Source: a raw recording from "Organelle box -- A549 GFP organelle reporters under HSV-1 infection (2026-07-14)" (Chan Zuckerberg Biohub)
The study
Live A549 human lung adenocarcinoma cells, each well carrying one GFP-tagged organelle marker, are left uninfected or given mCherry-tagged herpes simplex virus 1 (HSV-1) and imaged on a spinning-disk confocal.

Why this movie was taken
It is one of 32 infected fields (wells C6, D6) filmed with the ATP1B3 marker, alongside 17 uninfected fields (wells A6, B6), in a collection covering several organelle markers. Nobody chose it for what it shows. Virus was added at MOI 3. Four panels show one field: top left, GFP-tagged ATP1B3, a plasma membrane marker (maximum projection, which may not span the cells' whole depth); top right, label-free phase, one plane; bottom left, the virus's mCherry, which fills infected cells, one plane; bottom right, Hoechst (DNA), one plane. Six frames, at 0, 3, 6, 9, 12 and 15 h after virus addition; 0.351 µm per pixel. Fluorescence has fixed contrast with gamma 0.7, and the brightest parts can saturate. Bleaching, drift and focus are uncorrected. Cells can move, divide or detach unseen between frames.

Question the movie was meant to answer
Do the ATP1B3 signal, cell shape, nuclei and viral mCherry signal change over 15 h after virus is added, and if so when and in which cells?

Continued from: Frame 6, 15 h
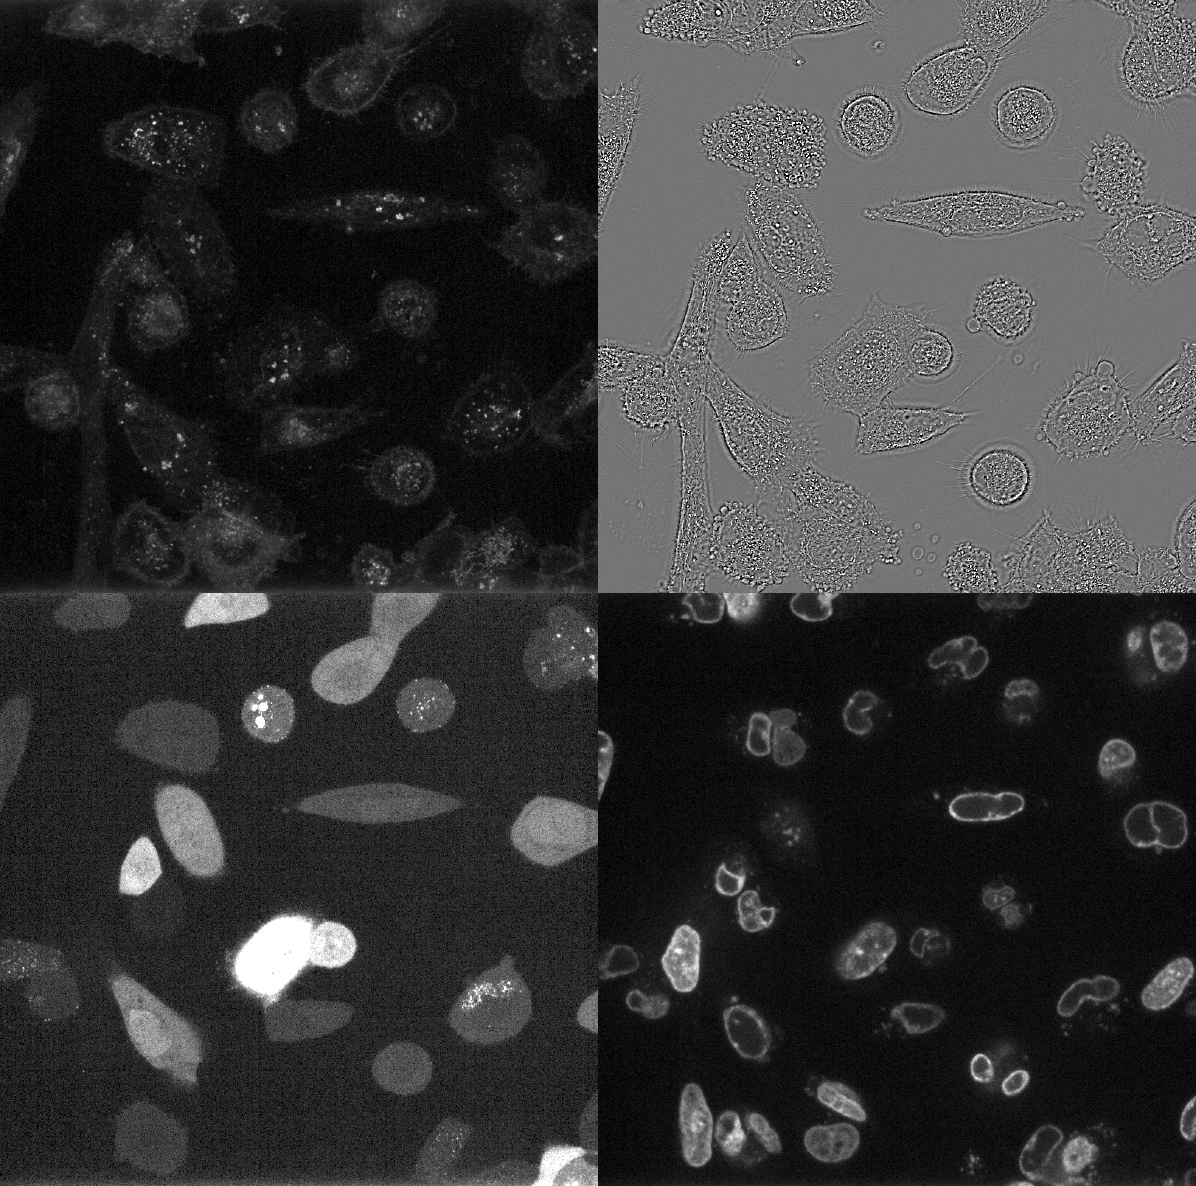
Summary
ATP1B3 helps the Na⁺/K⁺-ATPase reach the cell surface, while HSV-1 turns the nucleus over to its own replication. At 0 h the cells form a patchy, spread sheet without mCherry. By 3 h one ATP1B3-bright cell has fragmented apoptotically and others have contracted, before any reporter is detectable. Viral expression appears by 6 h in a few cells, spreads at 9 and 12 h, and reaches most cells by 15 h. From 6 h, and widely by 9–12 h, chromatin withdraws to the nuclear rim around dark interiors, probably viral replication compartments. The right-margin nucleus hollows before mCherry is detectable, and others while it is barely so. Cells round, narrow or retract, so much of the continuous sheet becomes separate cells by 12 h. One rounded cell re-spreads by 15 h while expressing mCherry. ATP1B3 falls steadily to about a fifth of its starting level, leaving weaker outlines with prominent puncta, probably endosomal or lysosomal; host shutoff, known from other work [PMC7925104], may prevent its replacement. Infection therefore progresses asynchronously, and contraction, reporter level and nuclear remodelling do not advance in step.

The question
All four change, and uninfected wells separate most of this from imaging effects. Viral mCherry rises from 6 h, including in the upper rounded cell, the spindle cell and the brightest gap-edge cell, and never appears in the three uninfected fields checked. Nuclei hollow from 6 h in a few cells and in about a third or more by 9–15 h; no uninfected nucleus reached the same measure of hollowing. Shape changes from 3 h, but the brightest cell stays broad and some early contraction may be stress; uninfected cells spread and close gaps. ATP1B3 is about half its starting level at 6 h, a third at 9 h and a fifth at 15 h, matched in two other infected fields, while the uninfected fields keep 60–87% at 15 h. Bleaching thus explains only part. The loss is infection-associated but also reaches cells without detectable mCherry, and whole-cell fluorescence cannot distinguish removal from the surface, lower synthesis or faster degradation. Surface labelling and shorter intervals are needed.

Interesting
1. Some infected cells gather mCherry into bright bodies inside the emptied nucleus. In the upper rounded cell they more than double in area between 9 and 12 h, and at 15 h a lower-right cell has a cluster following its curved nucleus, away from its ATP1B3 puncta. They may be accumulations of tagged viral protein in replication compartments; fluorescent tags on the capsid protein VP26 can form nuclear aggregates [PMC3432071], but the tagged protein here is not stated. Confidence is high for the nuclear position, low for identity. The upper-right round cell's small bodies lie mostly outside the nucleus and may differ. Z-stacks with ICP8 and capsid staining would test this.

2. Nuclear compartments may merge: the spindle cell's dividing DNA bar shifts between 9 and 12 h and is largely gone at 15 h, leaving an indented rim. This fits coalescing replication compartments, with moderate confidence because one plane could miss the bar. Labelled ICP8, z-stacks and a viral polymerase inhibitor would test it.

3. The cell with condensed chromosomes at 6–9 h became one round body with clustered nuclei, still mCherry-negative at 15 h. Mitosis may have failed and delayed viral expression, but absence of infection is possible. Confidence is moderate for failed division, low for delay. Follow histone and viral genome labels in synchronised infected and uninfected cells.

